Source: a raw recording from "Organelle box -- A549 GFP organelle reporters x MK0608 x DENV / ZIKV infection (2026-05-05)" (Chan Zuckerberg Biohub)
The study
Live A549 human lung adenocarcinoma cells carrying one GFP organelle marker and one mCherry virus reporter are filmed with dengue, Zika or no virus, and with MK-0608 (an inhibitor of viral genome replication) or its solvent DMSO.

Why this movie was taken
It is one of 15 fields of well E4 (Zika virus, DMSO), part of a systematic collection and not chosen for its content. Uninfected wells with DMSO (E2) or 30 µM MK-0608 (E3) are the comparisons. Top left: GFP-SEC61B, endoplasmic reticulum marker, maximum projection that may not span the cells' depth. Top right: label-free phase, one plane. Bottom left: mCherry pAL17, a Zika translocation sensor; from general knowledge, such sensors are anchored in the endoplasmic reticulum and enter the nucleus once the viral protease cuts them. Bottom right: merge, GFP green, mCherry magenta. Four frames, at 0, 6, 12 and 18 h after the first; filming began a few hours after virus was added, dose not given. 0.353 µm per pixel; gamma 0.7, fixed contrast, bright parts may saturate. No bleaching, drift or focus correction. Cells can move, divide or detach unseen between frames.

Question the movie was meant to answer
Do the endoplasmic reticulum marker, the sensor's location and the cells' shape change over 18 h with Zika virus, and if so when and in which cells?

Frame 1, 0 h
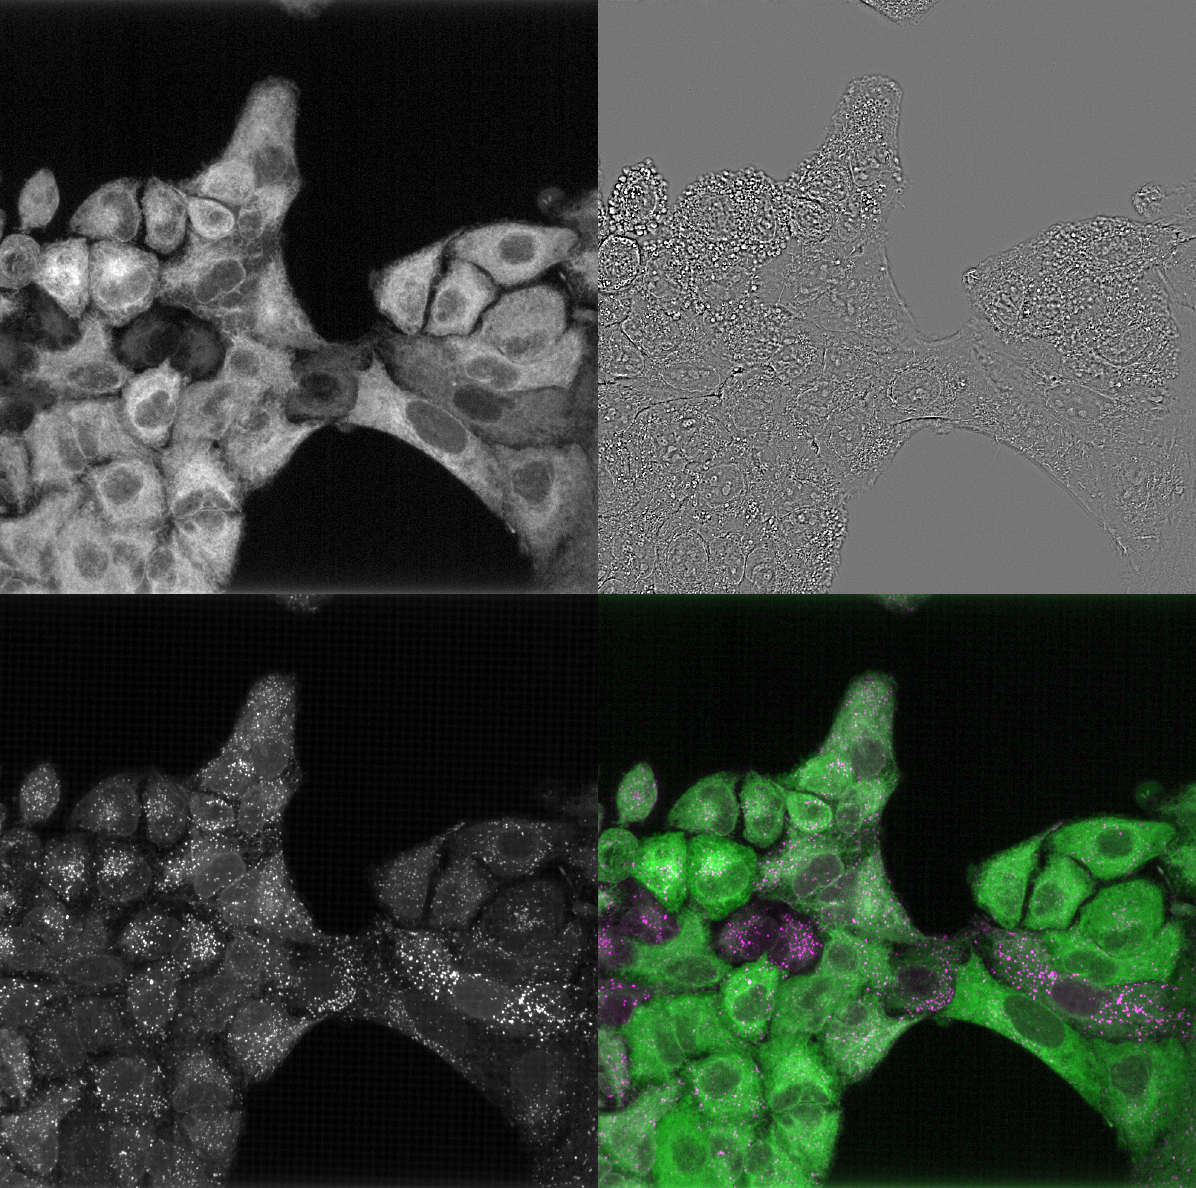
These A549 lung epithelial cells carry two readouts of a Zika infection. GFP-SEC61B sits in the endoplasmic reticulum (ER) membrane, continuous with the nuclear envelope, where flaviviruses are known to translate their polyprotein and fold membrane into replication sites. The pAL17 sensor should stay tethered at the ER until the viral NS2B-NS3 protease cuts it and frees mCherry to enter the nucleus. The experiment asks whether, and in which cells, viral protein production releases the sensor, reorganises the ER and damages the cell.

A few hours after virus was added, I see no convincing sign of infection. SEC61B fills the cytoplasm as a fine meshwork and rims many nuclei. Two compact cells on the left concentrate it diffusely beside the nucleus, but uninfected cells do this too, and it lacks the sharp-edged mass reported in Zika-infected cells. The cells form cohesive islands, some flat, others compact and granular in phase, as in uninfected wells, so granularity is not evidence of viral damage.

Sensor nuclei are dim. Some, like that of the elongated, SEC61B-poor cell on the right, are about twice as bright as the cytoplasm between puncta, but uninfected nuclei show similar ratios. Most bright sensor signal is cytoplasmic puncta, probably aggregates or lysosomes holding acid-resistant mCherry, and uninfected cells have them as well. Each cell is best compared with itself over time; virus may already have entered without enough protease to register.

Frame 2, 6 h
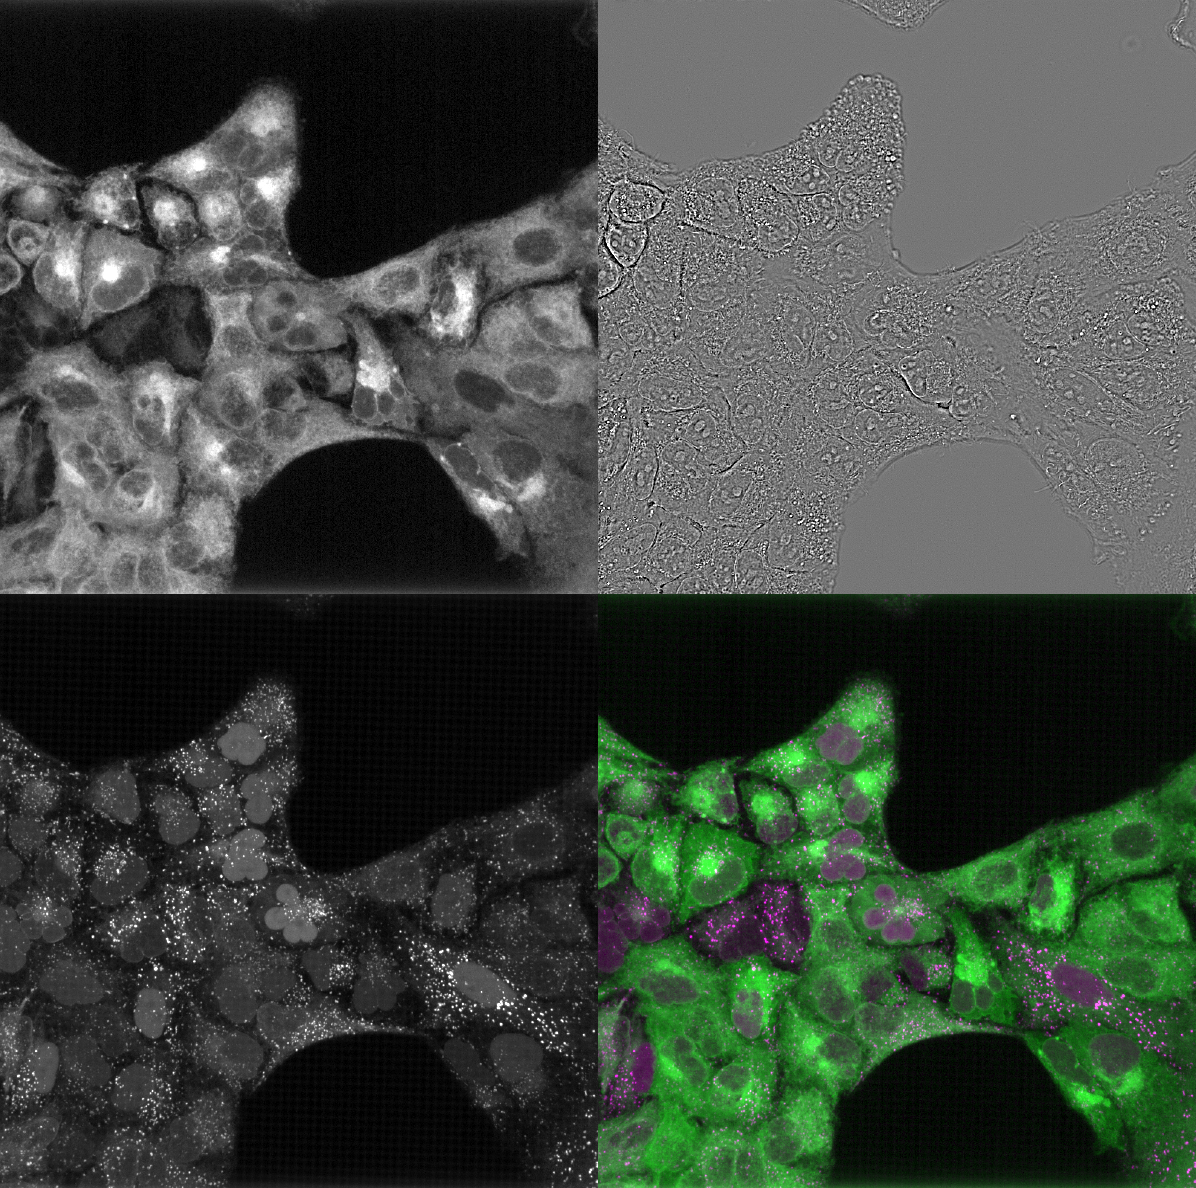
Zika's protease has probably become active in many of these cells. Sensor signal now fills numerous nuclei that were dim at 0 h, including that of the elongated, SEC61B-poor cell, whose nucleus is nearly twice as bright while its cytoplasm between puncta has not changed. This fits cleaved mCherry entering the nucleus.

Over the same interval, SEC61B has gathered into dense juxtanuclear masses in many cells, leaving a thinner surrounding meshwork. In other cells Zika gathers perinuclear ER into masses rich in viral proteins and double-stranded RNA [PMC10754076], though SEC61B alone cannot identify such sites. Several nuclei are lobed or clustered, but uninfected wells contain similar nuclei and one SEC61B-poor cell on the left already had a lobed nucleus at 0 h, so lobing alone is not a sign of infection.

Infection looks asynchronous: cells near the right-hand edge keep dark nuclei and even ER. The two readouts also match imperfectly. A central cell with a bright, clustered nucleus has only a small SEC61B focus, whereas two upper-left cells have compact masses and still dim nuclei. The cells are not collapsing: formerly compact, granular ones have spread, and the bridge between islands has broadened, as uninfected islands also do.

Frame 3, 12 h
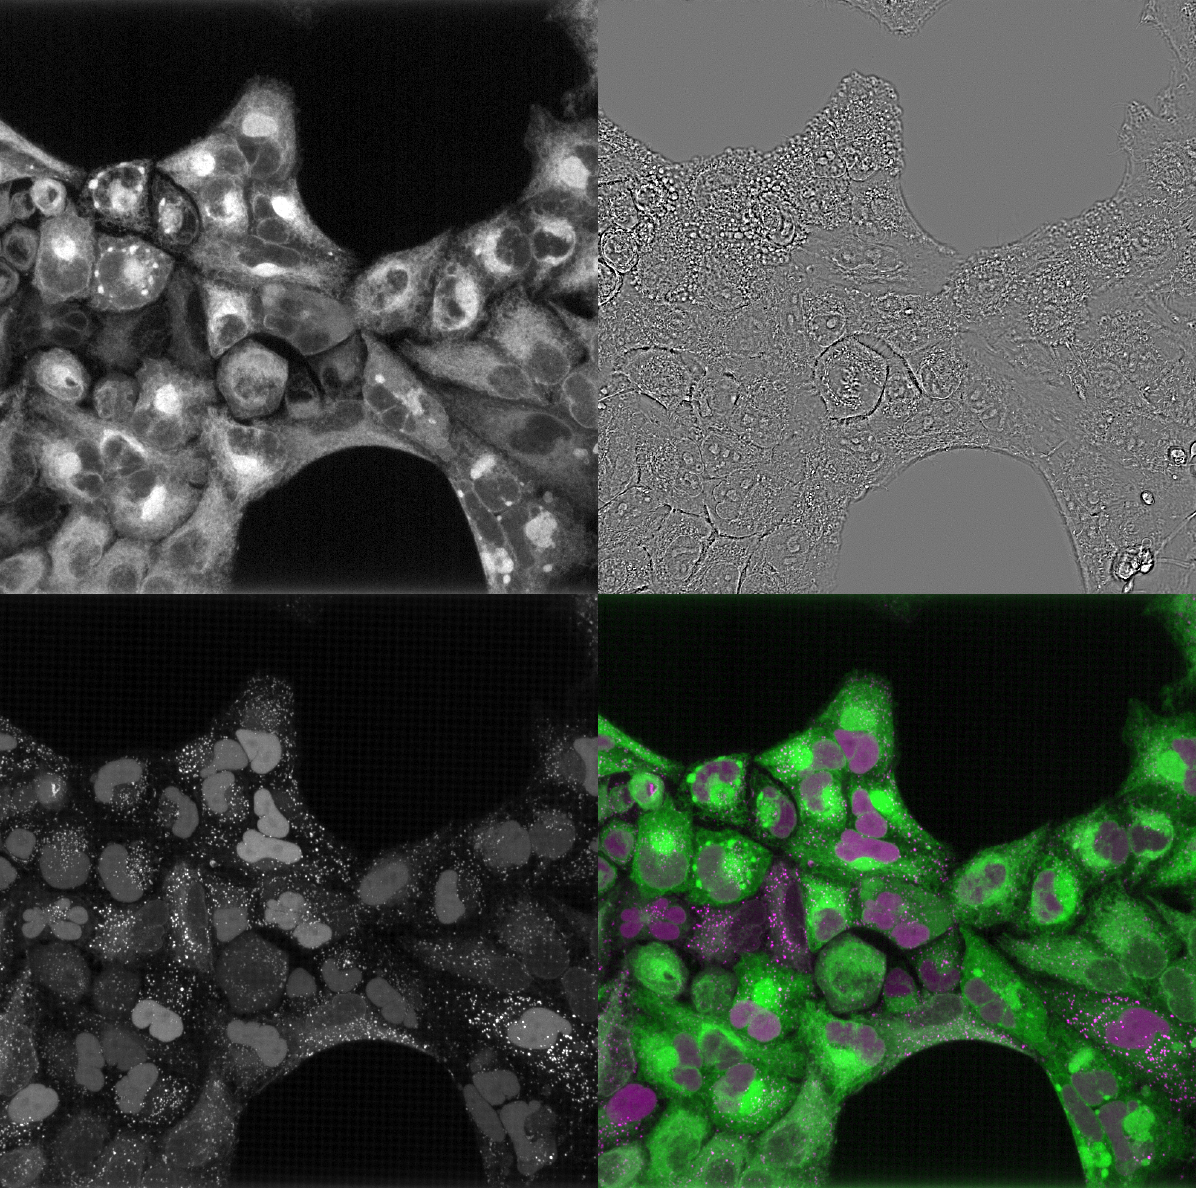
Zika protein production has probably spread to more cells and continued in those already positive. Sensor nuclei are brighter in much of the field, notably in the upper island, and now show along the upper right edge, where they were dark at 6 h; one very bright nucleus there belongs to a cell that was not clearly in view before. This fits continued cleavage outpacing loss of freed mCherry.

The ER is consolidating too: many diffuse juxtanuclear patches have become compact, sharply bounded SEC61B bodies, and some cells also carry smaller peripheral globules. Several nuclei curve tightly around a mass, so the mass probably indents them. The elongated SEC61B-poor cell has a brighter nucleus but no obvious mass, so the readouts remain imperfectly coupled.

Some neighbours at middle right and lower left keep fairly even ER and dim nuclei. Most cells remain attached. One central cell has rounded up in mitosis: phase shows its chromosomes lined up as a metaphase plate, and its sensor spreads through the cell without a nuclear boundary, as expected once the nuclear envelope has broken down. At least one cell in this infected field can therefore still enter mitosis, though its own infection cannot be read while the envelope is open. Refractile bodies at lower right may be dying cells or fragments.

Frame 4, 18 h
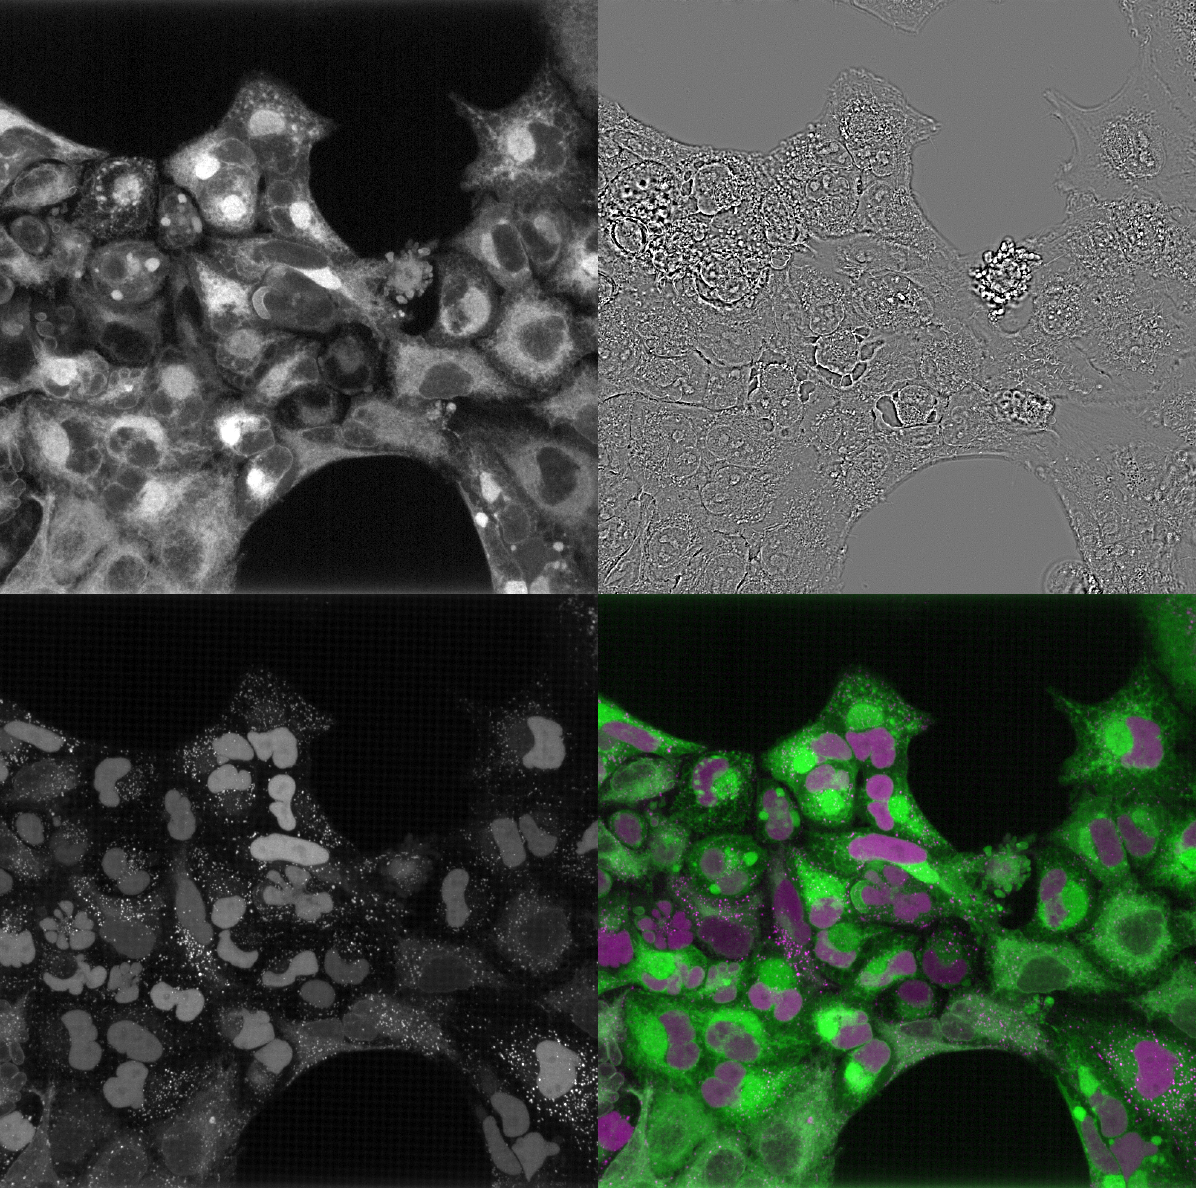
By 18 h Zika protein production has probably continued, and some cells are now being injured. More nuclei are strongly sensor-positive, especially at centre left, and the upper-right one has brightened by about 40%; several that were already positive have levelled off, perhaps because most of their sensor is cut. The ER still holds compact juxtanuclear masses. One upper-left cell now has a few large SEC61B globules where many small ones lay, perhaps through fusion, while its neighbour's large globules have given way to many small ones. The elongated SEC61B-poor cell has the brightest nucleus on that side but only a broad, smooth SEC61B halo around it, not a compact mass. The central cell with the clustered nucleus has gained a sharply bounded SEC61B crescent.

The far-left cell whose nucleus was already lobed now shows a flower-like cluster of many lobes.

Cell shape is changing too. Several cells have rounded inside clear spaces crossed by strands, and part of the upper-left island has become coarse and vacuolated. Where the islands meet, a contracted cell is covered in SEC61B-containing blebs, probably apoptotic; it lies where a sensor-positive cell was at 12 h. A shrunken, granular body lies nearby. Neither proves virus-specific killing. Daughters of the mitotic cell cannot be identified with certainty. Several cells at lower left and middle right keep even ER and dim nuclei, so they are probably uninfected or late.

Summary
In these A549 cells, SEC61B reports the ER membrane, where flaviviruses are known to make protein and build replication sites. The sensor should release mCherry to the nucleus once viral protease cuts it. At 0 h the ER was a diffuse meshwork and nuclei held no more sensor than uninfected ones can; most bright mCherry was in cytoplasmic puncta. By 6 h sensor filled many nuclei and SEC61B had gathered beside many of them. This probably marks rising Zika protease activity and ER remodelling. By 12 h more nuclei were positive, and many ER masses were compact and sharply bounded, often nested in a nuclear notch; one central cell was in metaphase. By 18 h strongly positive nuclei were more numerous, though several had levelled off, some cells had rounded within clear spaces, and one blebbing cell between the islands was probably dying. Most cells stayed attached, so ER and nuclear changes came well before any widespread cell loss. A minority kept even ER and dim nuclei throughout, consistent with asynchronous or incomplete infection.

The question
Largely answered. The ER marker and sensor both change clearly between 0 and 6 h, then further at 12 and 18 h, in most cells of the left and upper islands and later at the upper right. Several lower-left and middle-right cells change little. A second infected field shows the same course. Two uninfected DMSO fields and one uninfected MK-0608 field show no comparable rise in nuclear sensor and no compact ER masses, so both changes go with Zika. Nuclear lobing does not discriminate, since uninfected wells have lobed nuclei at every stage; only the notch around a dense mass seems linked to infection. Spreading of compact cells by 6 h is not infection-specific either. Rounding within strand-crossed spaces at 18 h recurs in the other infected field but was not evident in the uninfected ones. Six-hour gaps cannot order sensor release and ER condensation, and cells disagree: the elongated SEC61B-poor cell fills its nucleus without ever forming a compact mass, while two upper-left cells have compact masses at 6 h with nuclei still dim. Dependence on replication needs infected cells given MK-0608, which were not available here.

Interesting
1. Lobed nuclei probably belong to this cell line, but infection may exaggerate them. The flower-like nucleus was already lobed at 0 h, and the central clustered nucleus, with only a small SEC61B focus at 6 h, later lay beside a sharp SEC61B crescent. Lobing is certain, its increase uncertain. Count lobes per nucleus in infected and uninfected wells, and film histone and tubulin markers every few minutes, with lamin staining.

2. SEC61B forms round peripheral globules at 12 and 18 h, in the upper-left island and at lower right. In other cells Zika replication compartments start as scattered ER clusters that grow, merge and move to the nucleus [PMC10754076]; here one cell's globules became fewer and larger, but a neighbour's became smaller and more numerous. They could be such compartments or ER whorls promoted by marker overexpression. Their presence is fairly certain, their nature unknown. Test with electron microscopy, double-stranded RNA and NS3 staining, photobleaching recovery, and untagged cells.

3. Sensor puncta lose about 60% of their summed signal per cell area by 18 h, as in the other infected field, against roughly 10 to 30% in the uninfected ones, so bleaching alone is unlikely to explain it. Perhaps newly made sensor is cut before reaching them, or lysosomal turnover changes. Confidence in the loss is moderate, in the cause low. Add LAMP1, and use an uncleavable sensor.

